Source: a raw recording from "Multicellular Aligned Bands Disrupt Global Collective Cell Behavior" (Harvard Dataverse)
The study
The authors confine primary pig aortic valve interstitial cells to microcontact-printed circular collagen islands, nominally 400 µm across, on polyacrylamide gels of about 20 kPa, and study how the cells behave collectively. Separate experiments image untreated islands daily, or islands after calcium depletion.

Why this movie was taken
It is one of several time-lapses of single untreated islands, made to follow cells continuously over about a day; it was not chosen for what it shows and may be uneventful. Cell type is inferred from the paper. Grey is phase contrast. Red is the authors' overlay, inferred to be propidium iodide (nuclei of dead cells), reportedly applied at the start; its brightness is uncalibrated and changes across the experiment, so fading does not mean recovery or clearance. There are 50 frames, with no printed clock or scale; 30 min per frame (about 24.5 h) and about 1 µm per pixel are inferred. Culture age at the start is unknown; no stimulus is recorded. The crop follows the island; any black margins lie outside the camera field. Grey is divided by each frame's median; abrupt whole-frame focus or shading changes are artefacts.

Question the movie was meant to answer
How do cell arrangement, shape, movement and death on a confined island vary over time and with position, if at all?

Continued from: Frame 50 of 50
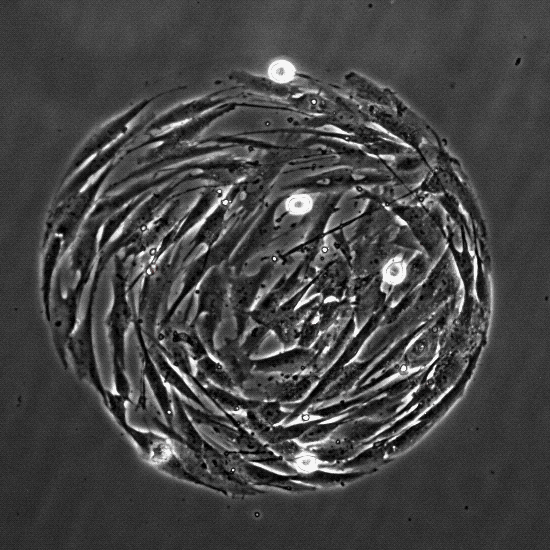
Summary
Aortic valve interstitial cells stay attached to the collagen island throughout. The boundary, neighbour contact and probably actomyosin tension organise them, though this movie does not measure force. Rim cells lie along the edge from 0 to 24.5 h. Interior cells are at first poorly aligned with the ring, but circular order spreads inward: by about 13.5 h the side away from the initial knot follows the edge, and from about 19 h many cells 50-100 µm from the centre do too. The knot is a lasting convergence point. Cells bend around it, and around a second point inside the opposite part of the island, for most of the movie, as expected of confined spindle-shaped cells, which form two alignment defects in a disc [PMC8767198].

From about 1.5 h, cells repeatedly round, form two lobes and respread, usually within 0.5-1.5 h. This is probably division, in the interior first and at the rim too from about 5 h. Clear rounding is sparse around 16-18 h, resumes at 18.5 h, and four cells are round at 24.5 h. Cells look more densely packed late, which fits proliferation, although focus differs.

Rim cells slide in opposite senses, leading tips at roughly 20-50 µm per hour: most of the lower and left rim goes one way, the upper right the other, without whole-island rotation. Propidium iodide marks only a few dead nuclei, all seen early; its later weakness could hide further deaths, and two other islands lose the signal at the same time.

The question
The movie answers this partly. It is clear on arrangement and shape: edge cells stay elongated along the rim, the interior grows more circular with time (frames 19-28 and 34-43), and cells at both positions round transiently (frames 1, 17, 25, 41 and 50). Movement is local and uneven, with opposed rim streams (frames 13-25 and 38-50) and one interior cell crossing its neighbours (frames 35-38). Probable division occurs in both regions in irregular bursts (frames 4-31 and 38-50). A rough count of bright rounded bodies gives similar numbers in the inner and outer halves by area, about 25 each, but it includes debris and misses some cells, so no rate difference can be claimed. It does not settle death: three nuclei are marked in frame 1, one marked cell arrives from off the island, and fading dye cannot exclude later deaths. Two other untreated islands also show repeated rounding and lasting alignment defects, but one shows no inward spread of circular order, so that trend is not general.

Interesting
1. Dead cells can be carried and pulled apart. One dead nucleus moves about 75 µm, mostly around the island, over frames 1-8 while another barely moves; a third smears into two traces (frames 3-8); and an unidentified body that reaches the rim in frame 29 slides along it for hours (frames 38-50). Where a corpse lies may therefore not be where the cell died. I am fairly confident of the movement, less of towing. Test: track a live caspase reporter alongside replenished dye and inert beads.

2. Retained processes may guide daughter respreading, as retraction fibres do in other cultured cells [PMC7614879]. Most clear pairs follow the old axis (frames 21-23), but one spreads across its bundle before probably realigning (frames 40-44). Moderate confidence in the pattern, low in the cause. Test: label chromosomes and actin, then cut the retraction fibres with a laser.

3. Opposed rim streams meet without collective rotation (frames 23-25 and 41-44), perhaps because each cell's polarity is set locally. Confident here, unsure elsewhere. Test: track labelled nuclei across many islands with and without N-cadherin blockade. Absolute distances need calibration: a 400 µm island would reduce those quoted by about 10%.

